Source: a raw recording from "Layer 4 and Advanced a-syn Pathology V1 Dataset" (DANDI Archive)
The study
Alpha-synuclein preformed fibrils, which seed Lewy-like aggregates, were injected into mouse primary visual cortex (V1), and neuronal calcium was imaged there in living mice months later. The file does not say whether this mouse got fibrils or was a control.

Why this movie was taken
It is one of many recordings collected to follow V1 activity, here in the group meant for advanced pathology, and was not picked for what it shows. Thy1-jRGECO1a mouse 1165, 12 months after injection, during a visual stimulation run labelled DG (read as drifting gratings; stimulus times not stored). Two-photon imaging of jRGECO1a, a red calcium indicator in excitatory neurons: brighter when they fire; it does not label aggregates. Left: fluorescence, fixed contrast. Right: same field, dF/F above each pixel's 30th percentile, 0% (black) to +41% (white); fine speckle is noise, embossed edges are tissue motion. 150 frames, 0 to 59.6 s, each averaging 4 raw frames (10 Hz), from the middle to late part of the run. Rigidly aligned (largest shift 9 px), smoothed in time and space; bleaching not corrected. Scale not recorded; view may be rotated or mirrored.

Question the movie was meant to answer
Which cells or areas in this field change in calcium signal during the run, when, and are changes separate or shared?

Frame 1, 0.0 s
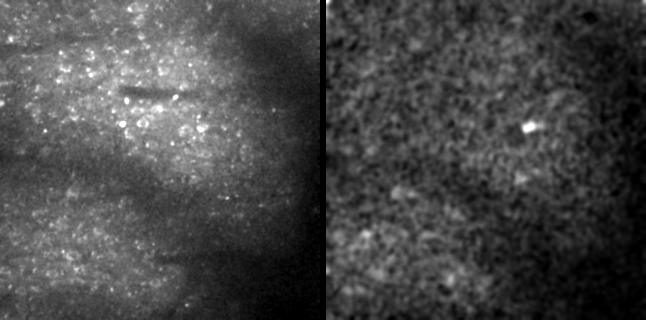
Excitatory neurons of mouse V1 are being read out through jRGECO1a, which brightens when spikes open voltage-gated calcium channels and calcium binds the sensor. Several cell bodies appear as rings because the indicator fills the cytoplasm and is mostly kept out of the nucleus; the haze between them is neuropil, the mixed dendrites and axons of many cells. The small steady dots could be cut processes or, as reported in Thy1-jRGECO1a mice (PMC6181368), indicator held in lysosomes; they cannot be read as synuclein aggregates. Dark bands crossing the tissue are probably shadows of overlying blood vessels, where signal is weak and activity hard to judge.

In healthy V1, gratings drive orientation-tuned subsets of neurons, so activity is normally sparse and differs between cells. The run asks whether that pattern appears here, in a mouse whose fibril status is unknown.

At this moment the network is in a shared raised state: neuropil across both patches stands roughly 12% above its own baseline. One compact cell among the bright somata of the upper patch, toward its outer flank, is far higher, near 40%, probably after a burst of spikes of its own. The broad rise could be common synaptic drive from a grating or from arousal, although uncorrected bleaching can also lift early frames a little.

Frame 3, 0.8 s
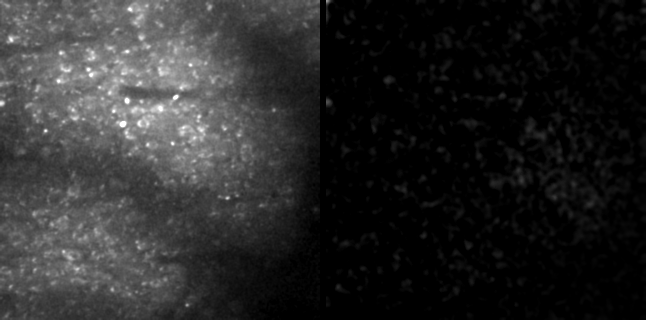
The network is coming down from a shared rise in calcium: across both tissue patches, neuropil and somata fall together to about their own baselines within 0.8 s, with most of the drop already visible at 0.4 s. The active cell in the upper patch follows the same course, dim by 0.4 s and no longer distinct at 0.8 s, as expected if its burst ended and calcium was pumped and buffered away while the indicator released it. In Thy1-jRGECO1a mice, responses fall by half in about 110 to 180 ms (PMC6181368), so this speed is plausible.

A common decline suggests that many axons and dendrites lost a shared drive, perhaps from a grating ending or a change in arousal; neither is recorded here. A small focus shift could contribute, since some somata also look less crisp. Bleaching is too slow to explain this fall.

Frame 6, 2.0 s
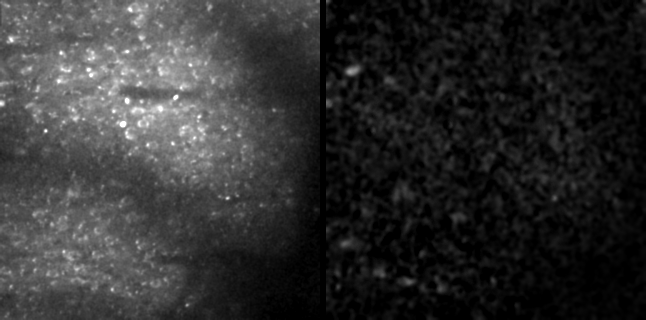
One neuron at the outer margin of the upper patch begins firing while the network around it is only starting to recover. It is indistinguishable from its surroundings until 1.2 s, stands out at 1.6 s and is brighter still at 2.0 s, so calcium is probably entering over repeated spikes faster than it is cleared. The signal is soma-sized and leaves its neighbours far behind, which fits a separate, cell-specific response, perhaps to a preferred grating, though stimulus timing is unknown.

Beneath it, a weak shared rise builds across the field, clearest by 2.0 s, with a few compact spots in the lower patch lifting slightly more. Neuropil probably is regaining common synaptic or arousal-related input. Part of this rise may not be local activity, since it extends into the vessel-shadowed, dim tissue, where scattered out-of-focus light or a small focus change could produce it. Separate and shared changes therefore overlap here.

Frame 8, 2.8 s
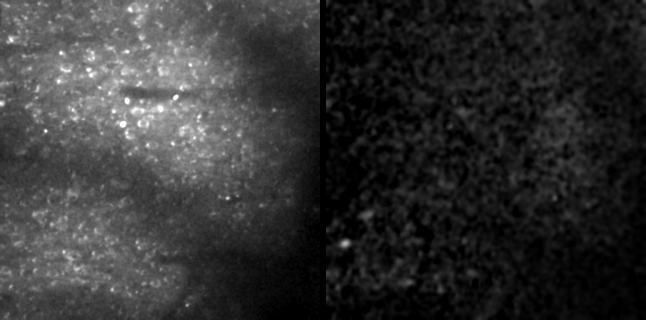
Activity passes from one neuron to others, on separate time courses. The cell at the outer margin of the upper patch fades by 2.4 s and has returned to its surroundings by 2.8 s, so its firing probably stopped soon after 2.0 s and calcium was cleared. Meanwhile a neuron at the edge of the lower patch, only faintly raised at 2.0 s, rises sharply by 2.4 s and stays high at 2.8 s. A nearby cell also comes up by 2.4 s and persists more weakly. Another, beside the dark slit in the upper patch, is brief: up at 2.4 s, mostly gone by 2.8 s.

These staggered, cell-sized responses could reflect different stimulus preferences or spontaneous firing; stimulus times are needed to tell.

The shared rise strengthens slightly by 2.4 s, then lingers mainly on the upper patch's dim flank. Its smooth spread there may be neuropil input, but defocused light or slight axial motion is equally possible.

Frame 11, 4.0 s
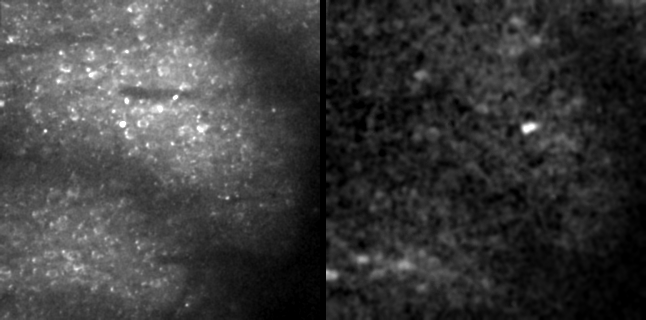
The network produces a second shared rise, and this time a group of neurons fires within it. Neuropil over both patches climbs through 3.2 s, peaks near 3.6 s at 11 to 12%, as high as at the start, and is already falling by 4.0 s. In the lower patch, the neuron that led at 2.8 s fades and is lost by 3.6 s. A neighbouring band lifts from 3.2 s: several soma-sized spots in brighter local neuropil, with one cell at the field's margin strongest. This clustering probably reflects shared local input, although the spots weaken unequally by 4.0 s.

In the upper patch, the flank neuron that was active at 0 s fires again: it switches on later than the neuropil, between 3.2 and 3.6 s, and stays bright at 4.0 s as the surrounding signal drops. Its calcium therefore reflects its own firing, not just background, and the response has now come twice. Fainter cells elsewhere in that patch also remain raised.

A grating or an arousal change could drive both patches. Tissue detail stays sharp through the rise, so displacement is unlikely to explain the shared change, though slight movement, suggested by the dark edge beside the brightest cell, may colour the weaker ones.

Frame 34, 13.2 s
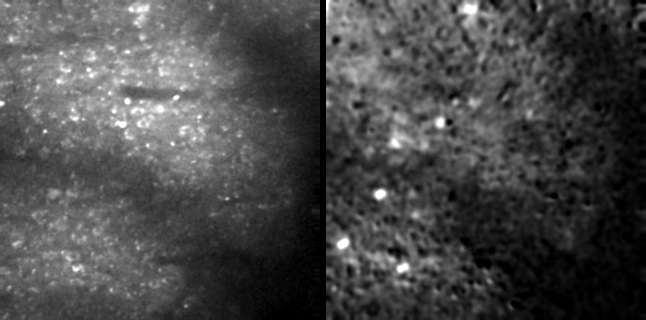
The network goes through two moderate shared rises and then its strongest so far, with some neurons following their own time courses within them. Neuropil in both patches reaches about 9% at 7.6 to 8.0 s, when a soma in the dim band between the patches fires well above it, and about 6% at 10.0 s; between and after these, at 9.2 and 10.8 s, it is close to baseline. It starts up again at 11.2 s, reaches about 17% at 11.6 s, and by 13.2 s is still at 11 to 14%, perhaps under grating or arousal drive.

The outer-flank neuron active at 4.0 s fires again, rising from 11.2 s, strong at 11.6 to 12.0 s and lost by 12.8 s, so its response recurs. The dim-band soma and another in the lower patch stay high from 11.6 s, while a second lower-patch cell joins only by 13.2 s.

The tissue has probably also shifted in depth during this last rise: previously indistinct somata become visible, others blur, and dark pits persist from 11.2 s. Some of the sustained rises may therefore be cells entering focus, and the bright-dark pair by the upper somata is probably displacement rather than firing. The 7.6 s rise shows no such loss of detail, so the dim-band soma's firing then is more secure.

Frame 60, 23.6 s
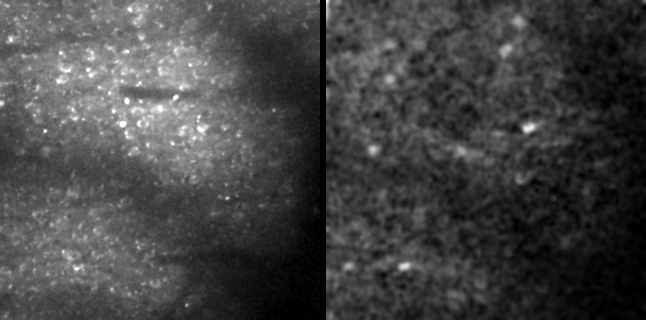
The network alternates between shared rises about 4 s apart and near silence, then re-engages with cells at staggered times. Neuropil peaks at 15.6 s, at 20.0 s (about 11%) and near 23.6 s. A smaller rise at 17.2 s falls off that spacing and comes with strong streaking, so movement probably makes much of it. After the 20.0 s peak, nearly the whole field is at or below baseline by 20.8 s and stays there to 21.2 s. Streaking and sharp dark pits at 20.0 s suggest the animal moved, so this fall probably mixes lost drive with a return of focus. The somata held high at 13.2 s in the dim band and lower patch are no longer distinct by 19.6 s.

One lower-patch neuron fires during the quiet: it emerges at 21.6 s, peaks at 22.0 to 22.4 s and fades by 23.2 s, so its activity is separate from the neuropil. Neuropil then rises across the field by 23.2 s, with several upper-patch somata above it, while tissue detail stays sharp. By 23.6 s the flank neuron seen at 4.0 and 11.6 s stands out most, and the lower-patch cell that was bright at 13.2 s is up again. The dark edge beside the flank neuron means slight displacement may exaggerate its rise.

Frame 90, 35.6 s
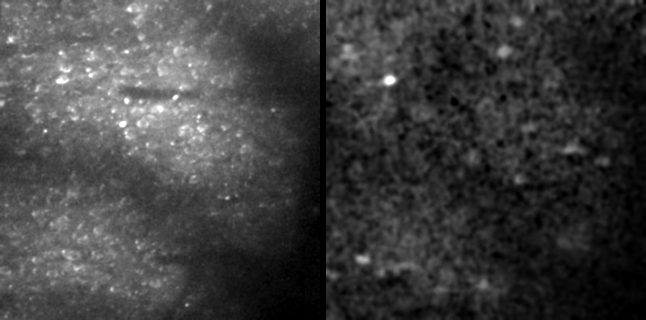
The network again cycles between shared raised states and near silence, with neurons firing at different times. A strong rise, about 14% at 27.6 s, is blurred by movement from 26.4 s and its size is unreliable. In the quiet after it, one neuron at the upper patch's outer margin fires strongly at 29.2 to 29.6 s. Neuropil over both patches then rises to 9 to 12% at 31.6 s, is at or below baseline from 32.8 to 33.6 s, and is up again by 35.2 s; the dimmest, vessel-shadowed tissue follows. The same steady dots near the slit become dark pits in both of these raised periods, so some displacement is present. It is slight at 31.6 s; it is clearer at 35.2 s but has mostly recovered by 35.6 s with the neuropil still as high. Most of the shared signal is therefore probably activity.

Individual cells separate more clearly. A soma-sized spot beside the slit emerges near 34.0 s, strengthens to 34.4 s and is lost by 35.2 s. An upper-patch neuron, only weakly raised at 23.6 s, then rises at 35.2 s and becomes the strongest by 35.6 s; its soma also brightens in raw fluorescence without a dark partner, favouring real spiking. A lower-patch cell joins by 35.6 s, while the earlier flank neuron is only weakly raised.

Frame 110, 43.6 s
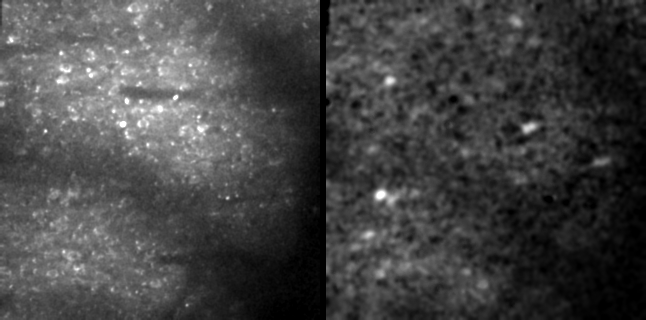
The network repeats its cycle. After the 35.6 s rise, the field falls to near baseline and one lower-patch neuron fires strongly at 37.2 to 37.6 s; a small shared rise at 38.0 s comes with blur and may be largely movement. Neuropil in both patches then reaches about 9% at 39.6 s, falls to near silence from 40.8 to 42.4 s and is raised again by 43.2 s, peaking at 43.6 s. Tissue detail is nearly as sharp in this last rise as in the quiet before it, and most bright steady dots rise with their surroundings, so the few dark pits mean only slight displacement.

Several neurons fire through the quiet, each on its own course, which argues that this is not simply a silent cortex. The upper-patch neuron that dominated at 35.6 s is up at 40.8 to 41.2 s, fades by 42.0 s, then reappears at 43.6 s. A cell beside the slit joins at 41.2 s and holds to 42.4 s, while one lower-patch cell ends by 41.6 s and another persists past it. These changes occur against a steady background, favouring spiking over refocusing.

As neuropil recovers, the dim-band soma that was high at 11.6 to 13.2 s becomes the strongest, beside a weaker neighbour. Both were faintly raised beforehand, so firing is likely. On the upper flank, the neuron seen at 4.0, 11.6 and 23.6 s rises again; its dark edge may exaggerate the change a little.

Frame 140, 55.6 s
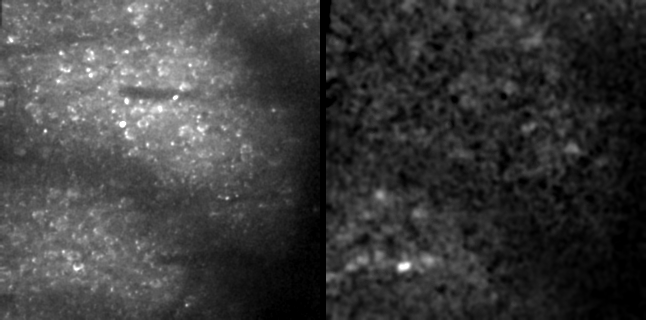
The network goes through further falls and recoveries, and the lower patch comes to lead. A rise of 11 to 15% at 48.0 s begins under strong streaking from 46.4 s, so movement inflates or hides part of it. At 51.6 s neuropil is raised more in the lower patch than in the upper (about 13 against 8%), with one lower-patch soma firing strongly and already weakening at 52.0 s. By 52.4 s nearly the whole field is at or below baseline, including vessel-shadowed tissue, and it stays low to 54.4 s. Tissue detail is unchanged across this fall, so lost drive is the likelier cause than focus, though uncorrected bleaching can deepen late quiet periods.

Two neurons fire in that quiet. The one at the upper patch's outer margin, also active at 29.2 s, is strongest at 54.0 to 54.4 s and lost by 55.2 s; another, on the far side of that patch, is up from 53.6 to 55.2 s. Their calcium is independent of the shared state.

Neuropil is rising again by 55.2 s. A different lower-patch neuron, the one that fired at 13.2 and 23.6 s, emerges then and dominates at 55.6 s, its soma also brighter in raw fluorescence, which favours spiking. Weaker neighbours rise beside it, perhaps through common local input. The dim-band soma that was strongest at 43.6 s returns weakly in both the 51.6 and 55.6 s rises but not in the quiet between, which fits shared drive.

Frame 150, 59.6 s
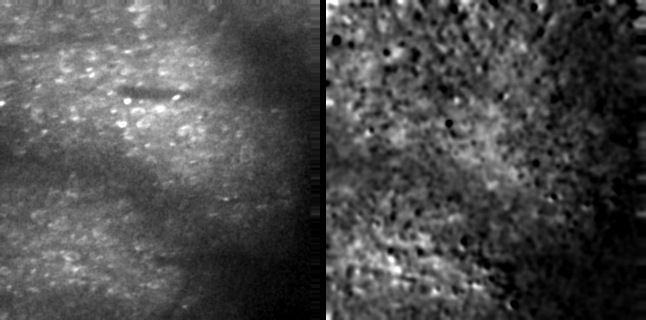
The lower-patch ensemble reorganises as its neuropil signal falls, and a last field-wide rise then hides its cells. The neuron that dominated at 55.6 s drops by 56.4 s, while the dim-band soma at that patch's upper edge, the one that fired at 43.6 s and was already rising at 55.6 s, takes over, stays strong to 57.6 s and fades by 58.8 s. The first neuron recovers by 57.6 s and stays high, a margin cell peaks around 57.6 to 58.4 s, and a neighbour strengthens by 58.8 s. The lower patch's background is lowest near 56.8 s, but the upper patch's is climbing to about 10%.

Separate spiking in bouts is one reading, supported by the dim-band soma and the first neuron having both fired in sharp tissue before. But the tissue is displaced from 56.8 s, and its fine detail now resembles that of 13.2 s more than that of the usual plane. Much the same set of cells is bright as in that earlier episode, and three of them come up in the same order. A shift to the same other depth, or movement that drives these cells, could therefore produce part of the pattern. The bright-dark pair below the slit is probably a shifted steady dot.

By 59.6 s both patches and shadowed tissue are raised, but raw structures smear sideways, suggesting movement. Shared drive may contribute, though its size and the cells' apparent loss cannot be trusted.

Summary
Excitatory neurons of V1 in this field alternate between shared, field-wide calcium rises and near silence, with individual cells firing on their own schedules over that rhythm. jRGECO1a reports spiking in somata and the summed activity of axons and dendrites in the neuropil. Over the whole run neuropil rises recur every 4.0 s (near 0, 4, 8, 12, 16, 20 s and on to 59.6 s), typically 8 to 17% and about 1.2 s wide. The rise near 12 s is prolonged to about 14 s while the tissue is displaced; smaller off-beat rises come at 10.0, 17.2 and 38.0 s, the last two with blur. Image sharpness does not follow the 4 s rhythm, and many rises leave it unchanged. That favours drive locked to a repeating grating over arousal or movement. In other work, neuropil in mouse V1 responds to gratings more reliably than nearby somata (PMC5519560).

Cells joined differently. Single neurons fired in the quiet at 22.0 to 22.4, 29.2 to 29.6 and 37.2 s, and two near 54 s; others rose with the neuropil, as at 35.6 and 55.6 s. Displacement is strongest near 13, 17, 20, 27, 47 and 57 to 59.6 s.

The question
The movie answers this partly. Calcium changes are both shared and separate. Shared rises involve neuropil in both patches and recur every 4 s; shadowed tissue rises by a similar fraction, so scattered light from the same neuropil may carry them there. Separate changes are clearest in single somata over low background: lower-patch cells at 2.8 s, one at 22.0 to 22.4 s, several at 40.8 to 42.4 s, and an outer-margin cell at 29.2 and again at 54.0 to 54.4 s. Timing is good to about 0.4 s. Cells brightening at 11.6 to 14, 27, 47 and after 56.8 s are less certain because tissue moved; those at 43.6 s are not affected in this way. Without stimulus times, tuning cannot be assigned; without fibril status, nothing can be attributed to pathology.

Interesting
1. The 4 s rhythm is probably a population response to each grating. Three other grating runs of this dataset, from two other mice, share the 4.0 s period, while a spontaneous run lacks it. Stimulus light reaching the detector is a poor fit, because the rise scales with tissue brightness instead of adding equally everywhere. I am confident of the rhythm, fairly confident of the link to the stimulus. Recover stimulus and locomotion times, and image with the screen covered.

2. Two recurring cells differ in how far they can be trusted. The upper-flank neuron rises well above its surroundings in the rises at 0, 4, 11.6, 23.6 and 43.6 s and only modestly or not in the others, mostly in sharp tissue; it might prefer one grating. A lower-patch neuron fires strongly near 14, 27.5, 48 and 59 s, but all four bouts fall during or just after displacement, so movement-related firing or refocusing could explain it; weaker responses at 15.6 and 51.6 s, in sharp tissue, show it is also active without that. Align both traces to grating direction and locomotion over many repeats, after subtracting local neuropil.

3. Another lower-patch neuron stays raised from about 41 to 43.5 s, longer than most bouts, beginning in the quiet. This could be sustained spiking or, less likely given the steady background, slow focus drift. Confidence is moderate. Faster volumetric imaging or targeted electrophysiology would separate these; comparing bout lengths across fibril and control mice would test relevance to pathology.

